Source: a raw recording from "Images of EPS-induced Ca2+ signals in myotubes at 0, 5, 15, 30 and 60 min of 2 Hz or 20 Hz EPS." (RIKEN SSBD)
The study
Differentiated mouse C2C12 myotubes (cultured skeletal muscle cells) receive low-frequency (2 Hz) or high-frequency (20 Hz) electrical pulse stimulation (EPS) for up to 60 min, as a culture model of muscle contraction. Four clips are available, each of a different field: 2 Hz at nominal 0, 5 and 30 min, and 20 Hz at 0 min.

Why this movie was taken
It is the nominal 0 min time point at 2 Hz. Grey is the fluorescence of a Ca2+ indicator (name unknown, GFP filter setting), brighter when intracellular Ca2+ rises; differences between cells may also reflect indicator amount and thickness. Single panel, 10x objective, probably widefield, 1.29 µm per pixel, field 867 x 660 µm. 46 frames, 0.641 s apart, 50 ms exposure, 0 to 28.9 s. The clip is thought to begin before EPS, which then stays on; the switch-on moment is not recorded, and pulse voltage and width are unknown. Imaging is slower than the pulses, so any pulse-locked signal would be aliased, appearing to repeat about every 2.3 s (3-4 frames); single transients and twitches are not resolved. Contrast is fixed, with gamma 0.8 and no bleach correction.

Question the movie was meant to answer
Does the Ca2+ signal of myotubes change around the start of 2 Hz stimulation, and if so when and in which cells?

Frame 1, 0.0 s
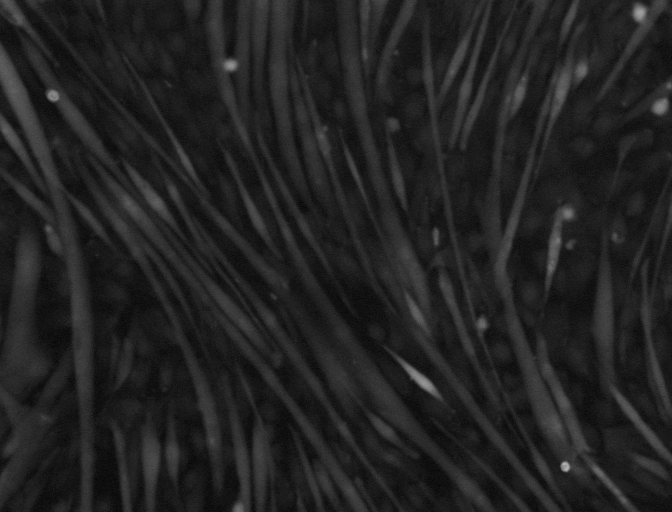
Differentiated C2C12 myotubes fill this culture: long, multinucleate cells made by fusion of myoblasts, lying in roughly parallel bundles. Dim, flat cells between them are probably unfused mononucleated myoblasts, and the short bright spindles may be thin or immature myotubes. The few small, round, bright bodies are probably rounded or dying cells.

In skeletal muscle, depolarization of the surface membrane is sensed by Cav1.1, which opens RyR1 and releases Ca2+ from the sarcoplasmic reticulum. Ca2+ binds troponin and permits contraction, and SERCA then pumps it back. Field pulses at 2 Hz should engage this pathway in cells whose membrane and release machinery are mature enough. If SERCA and buffers do not clear each release before the next pulse, cytosolic Ca2+ should build to a raised level, which this slow imaging could detect even though it cannot follow single transients.

For now the myotubes look quiescent: the indicator is dim and fairly even along most of them, with no local hot spot or wave front, consistent with low resting Ca2+ before stimulation. One frame cannot prove rest, however. The brighter spindles could hold more Ca2+, or simply more indicator or a thicker cell body, so each cell's own later change is the useful measure.

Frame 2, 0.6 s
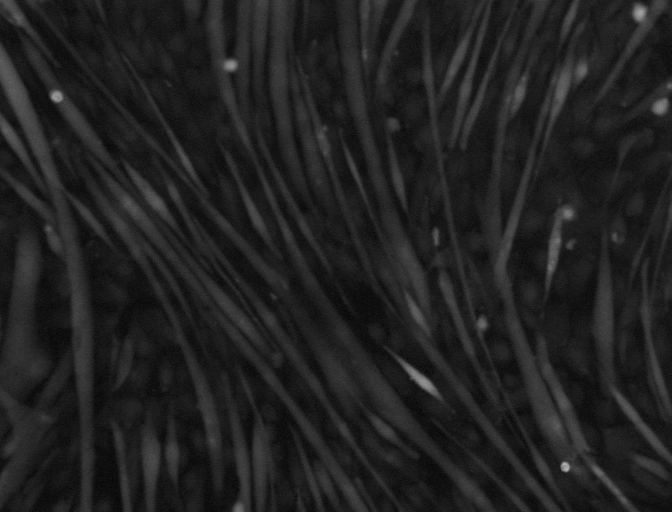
The myotubes remain quiescent over this 0.64 s. Indicator brightness along the long fibres and in the brighter spindles matches the first frame, with no rise in any single cell or shared across the field. The fibres also hold their positions, so no shortening is visible. This is consistent with closed RyR1 channels and low resting Ca2+ before EPS, although a brief release and twitch falling between two exposures would be missed.

The one clear movement is a small round body over a myotube in the upper-left bundle, which shifts by roughly 5 µm while the myotube beneath it and its neighbours stay still. That argues against contraction carrying it; it is probably a loosely attached, rounded or dying cell drifting in the medium. Its ring-like appearance also fills in, which may be rotation or a small change in height rather than a Ca2+ change.

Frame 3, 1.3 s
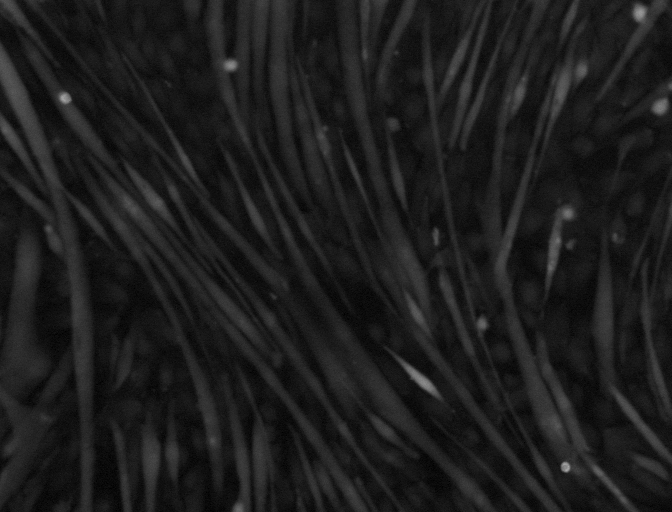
The myotubes stay at rest through a third frame: neither the long fibres nor the brighter spindles gain indicator signal, and none shortens or is pulled sideways. The fibres are in fact dimmer by roughly a tenth to a sixth, but spindles, flat cells and cell-free gaps dim with them, so this is a shift in illumination or background and not a fall in Ca2+. Each cell's baseline is therefore best judged against its neighbours. There is still no sign that 2 Hz pulses are driving enough sarcoplasmic reticulum release to raise cytosolic Ca2+, though three samples cannot exclude brief transients between exposures.

The round body over the upper-left myotube keeps travelling, now by about 10 µm, roughly twice its previous step, while the fibre beneath it does not move. At about 16 µm/s it is far faster than cell crawling, which usually covers micrometres per minute or less. This strengthens the reading of a detached, probably dying cell or fragment carried by the medium. Its changing internal pattern fits rolling, so its brightness should not be taken as Ca2+ signalling.

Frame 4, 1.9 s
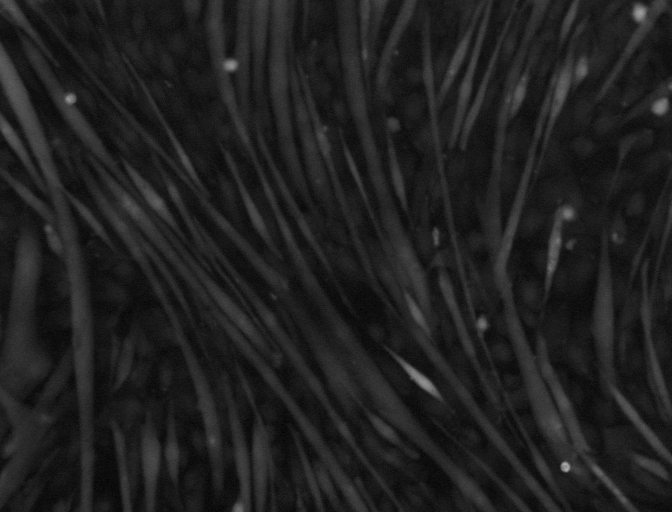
The myotubes are still quiescent: the long fibres and brighter spindles regain some of the brightness lost in the previous frame, but the background recovers with them, so no cell changes relative to its surroundings. Fibre tips and edges hold position. The baseline now spans four samples over about 1.9 s, long enough to cover nearly four pulse periods at 2 Hz. If pulses were already on and Ca2+ were building up between them, some rise specific to the myotubes might have begun to show. Its absence fits a pre-stimulation state, but it does not exclude pulses that fail to excite these cells, or releases that SERCA clears between exposures.

The round body over the upper-left myotube moves on by about 7 µm, less than its previous step, again without any displacement of the fibre below. Its uneven speed fits a detached cell or fragment drifting or rolling in the medium, and still gives no evidence of contraction.

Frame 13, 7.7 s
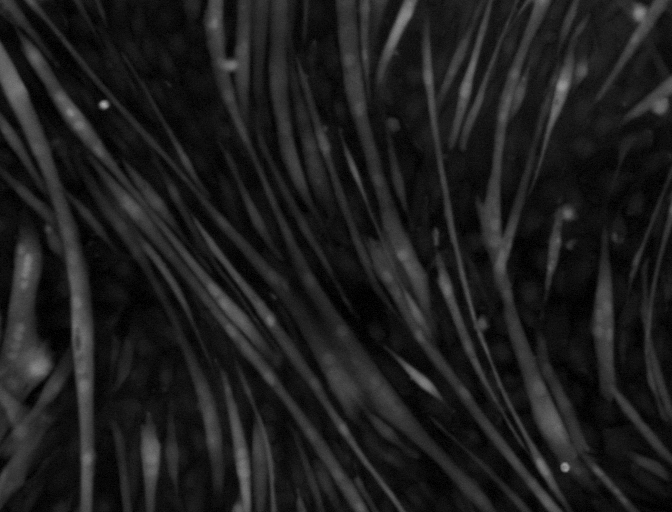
Many myotubes abruptly raise intracellular Ca2+ between 7.1 and 7.7 s. Until then no myotube had gained signal relative to its surroundings; the slow dimming of the whole field was shared by cells and gaps. Fibres that do not touch, from the broad myotube at the left edge to the branched one at the upper right and the short spindle at the lower edge, brighten within one 0.64 s interval, typically to about twice their resting signal above background. That synchrony fits a field pulse depolarizing many cells together, with Cav1.1 opening RyR1, better than a wave passing from cell to cell. It is probably the start of EPS, though one frame cannot separate a single release from a lasting rise.

The response is selective: some neighbouring fibres change little, and the bright central spindle and the flat cells between fibres do not brighten. This probably reflects differences in excitability or release machinery, and shows that high starting brightness did not predict a response. Rows of bright spots in the left-edge myotube are probably nuclei. They were already somewhat brighter than the cytoplasm at rest, from thickness or dye, and now gain proportionally more, as if the exposure caught nuclear Ca2+ outlasting a cytosolic release. No clear shortening is resolved.

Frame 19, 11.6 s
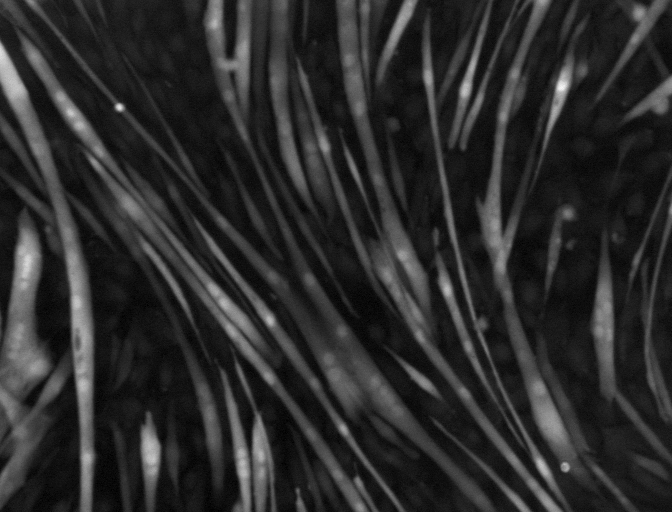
The myotubes now hold Ca2+ well above rest, so the step at 7.7 s was the start of a lasting, pulsing rise. Most fibres reach about full height at once: they double again by 8.3 s, sag until 9.6 s, peak again at 10.9 s at a similar level once background drift is allowed for, and are about a fifth lower at 11.6 s. Recruitment is nearly complete, because almost all the responding area had brightened by 8.3 s. This fits 2 Hz release through RyR1 that SERCA and buffers only partly clear before the next pulse. In human myotubes Ca2+ decays about six times more slowly than in adult fibres, and SERCA is scarce (PMC4545874). With aliased sampling, the dips need not mean recovery.

A few compartments rise slowly instead: the tapered tip of the left-edge myotube and a thin myotube near the lower-edge fibres brighten over several exposures. The tip may be a poorly coupled end, or a small adjoining cell, filled by diffusion.

The flat cells between fibres and the bright central spindle do not respond; their brightness only follows the background. Nuclear spots in the left-edge myotube are less prominent than at 7.7 s because its cytoplasm has risen more. No sustained shortening is visible.

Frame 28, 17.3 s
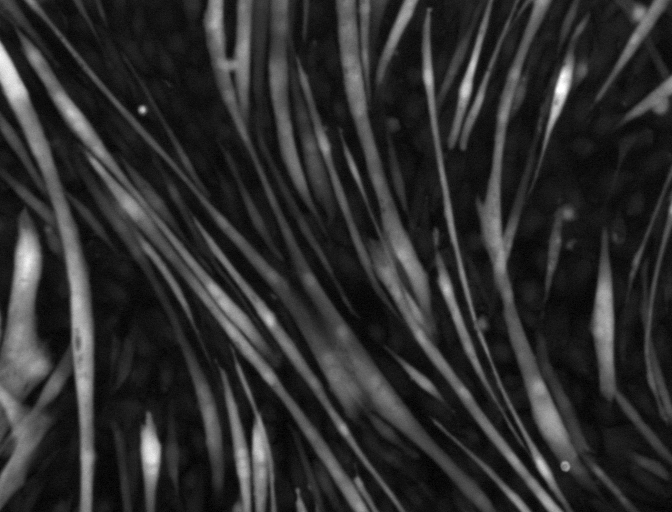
The myotubes are holding Ca2+ above rest about 10 s after the step, through another 11 or so pulses if EPS runs at 2 Hz. Their signal rises and falls together three times, with peaks near 12.8, 14.8 and 16.7 s and dips near 12.2, 14.1 and 16.1 s. Neither peaks nor dips climb much in most long fibres, so release through RyR1 is probably already balanced by SERCA uptake and buffering, and the higher level now than at 11.6 s is mainly sampling phase. Two cells still build up: the short spindle at the lower edge and, until about 14.8 s, the upper left-edge myotube, whose dips become shallower. Their clearance may be slower.

The repeated shared dips fit aliased pulse-locked Ca2+ on a raised base. Nuclear spots stand out during them and fade into brighter cytoplasm at the peaks, as if nuclear signal swings less than cytosolic signal.

The flat cells between fibres remain dark, still consistent with immature coupling. The fibres keep their positions, so there is no sustained shortening, though brief twitches could be missed.

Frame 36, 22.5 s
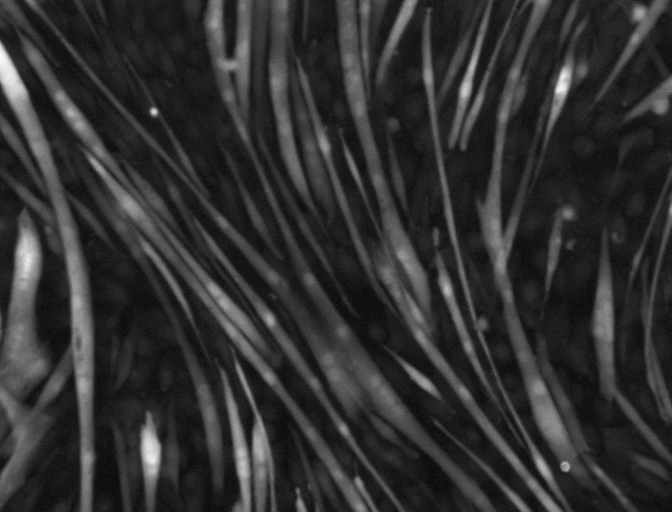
The myotubes are still cycling Ca2+ with the pulses, so their lower signal now is a phase of the cycle and not recovery. At 19.3 s and again at 21.2 s almost every responding fibre brightens in the same exposure, then fades over the next two. If EPS runs at exactly 2 Hz, each exposure falls about 0.14 s later in the pulse cycle, so this order suggests a quick rise and slower decay, as expected for fast RyR1 release followed by SERCA uptake and buffering. Nuclear spots again stand out as the cytoplasm dims, supporting a smaller nuclear swing.

These are the brightest peaks so far, but release has probably not strengthened: unresponsive spindles, flat cells and cell-free gaps all brighten together from 19.3 s and begin to fade by 22.5 s. Allowing for that shared shift, the peaks match those near 14.8 s. The flat cells' greater visibility is therefore background, with no sign of their own Ca2+ response.

A thin myotube near the lower-edge pair is about a tenth brighter than at 17.3 s even in this low phase. It has responded since the start and swings little, so Ca2+ is accumulating there slowly. No sustained shortening is visible.

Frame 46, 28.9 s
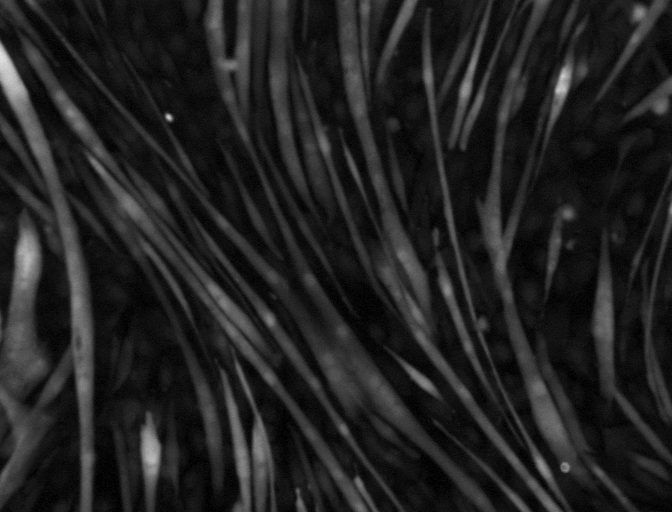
The myotubes are still being driven to release Ca2+ in step as the clip ends. Almost every long fibre is dim at 27.0 s, brightens by 27.6 s and fades over the next two exposures. This repeats the quick-rise, slower-fall order seen from 21.2 s, supporting pulse-locked RyR1 release followed by SERCA uptake and buffering, although aliasing hides the true kinetics. The signal is lower than at 22.5 s, a similar sampling phase, but unresponsive cells and the background have also dimmed. Allowing for this, only about a tenth is lost, and the last peak is as high as that near 23.1 s, so there is no clear fatigue or store depletion.

Nuclear spots again merge into the cytoplasm at the peak and stand out as it fades, though they are now faint in the left-edge myotube. The short spindle at the lower edge stays bright but still follows the pulses, falling by about a fifth to a quarter from peak to trough where a typical fibre falls by about two fifths. Slow clearance or a near-saturated indicator could explain this.

The flat cells darken along with the background and do not brighten at the myotubes' 27.6 s peak, so they still show no response. The myotubes show no sustained shortening; unresolved twitches remain possible.

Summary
In myotubes, a depolarizing pulse makes Cav1.1 open RyR1, the sarcoplasmic reticulum releases Ca2+, and SERCA pumps it back. The movie reports only the Ca2+; this pathway is known from other work. From 0 to 7.1 s the myotubes showed no Ca2+ rise of their own. Whole-field brightness drifted down, later up and down again, in cells and gaps alike, so it is illumination or background and not bleaching or Ca2+. By 7.7 s many separate fibres had brightened within one 0.64 s interval, and nearly all the responding area had done so by 8.3 s. Ca2+ stayed above rest to 28.9 s, rising and falling about every 2.1 s in step across fibres, as expected for aliased pulse-locked release on a raised base. In a typical fibre about half of the rise remains at the low point. Once the drift is removed, most fibres' peaks were near full height from the start and stayed similar; the brightest frames, at 19-21 s, owe much to drift. Nuclear spots stood out in low phases and merged into the cytoplasm at peaks. The flat cells showed no response, and no fibre visibly shortened for long.

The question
Yes: myotube Ca2+ rises sharply between 7.1 and 7.7 s and stays raised, with shared oscillations. The 1.3, 7.7 and 17.3 s frames show this. Most long fibres respond, as does the short spindle at the lower edge. That spindle, a thin myotube beside the lower-edge pair and some tapered tips keep building for several seconds, while several initially bright spindles and the flat cells do not respond. The movie answers clearly whether, when and in which cells Ca2+ changes, but only partly whether EPS is the cause. Synchrony and aliasing fit 2 Hz pulses: the rhythm implies about 2.03 Hz, the 2 Hz clip at 5 min shows the same rhythm, and the 20 Hz clip shows a step without it. Ca2+ rises locked to pulses are also reported in C2C12 myotubes at 1 Hz (PMC3534077). Still, the switch-on was not recorded and there is no unstimulated control. True transient size, kinetics and twitches remain unresolved; absent shortening would fit the immature contractility usual in C2C12 myotubes (PMC4650824).

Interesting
1. Some compartments integrate the pulses. The tip of the left-edge myotube fills over about 5 s and then hardly swings, and the short lower-edge spindle swings by about a fifth to a quarter where a typical fibre swings by two fifths. They may clear Ca2+ slowly, receive it by diffusion, or have near-saturated indicator; the tip could be a separate small cell. Confidence is high in the observation, low in the cause. Fast imaging with a low-affinity indicator, membrane labelling, and SERCA inhibition in neighbouring fibres would test this.

2. Most nuclear spots swing less than nearby cytoplasm, so nuclei may smooth the pulses, which could matter for Ca2+-dependent transcription. The pattern recurs in every cycle, but confidence in the cause is only moderate, because widefield signal mixes layers and dye can behave differently in nuclei. Confocal imaging with nucleus-targeted and cytosolic sensors would test it.

3. Initially bright spindles, including the central one, do not respond; their apparent dimming before 7.7 s reverses later with the whole field, so it is neither bleaching nor falling Ca2+. They may be immature cells loaded with more indicator. Confidence is high for non-response, low for identity. Ratiometric imaging, caffeine to test stores, and later staining for Cav1.1, RyR1 and myosin would separate these possibilities.

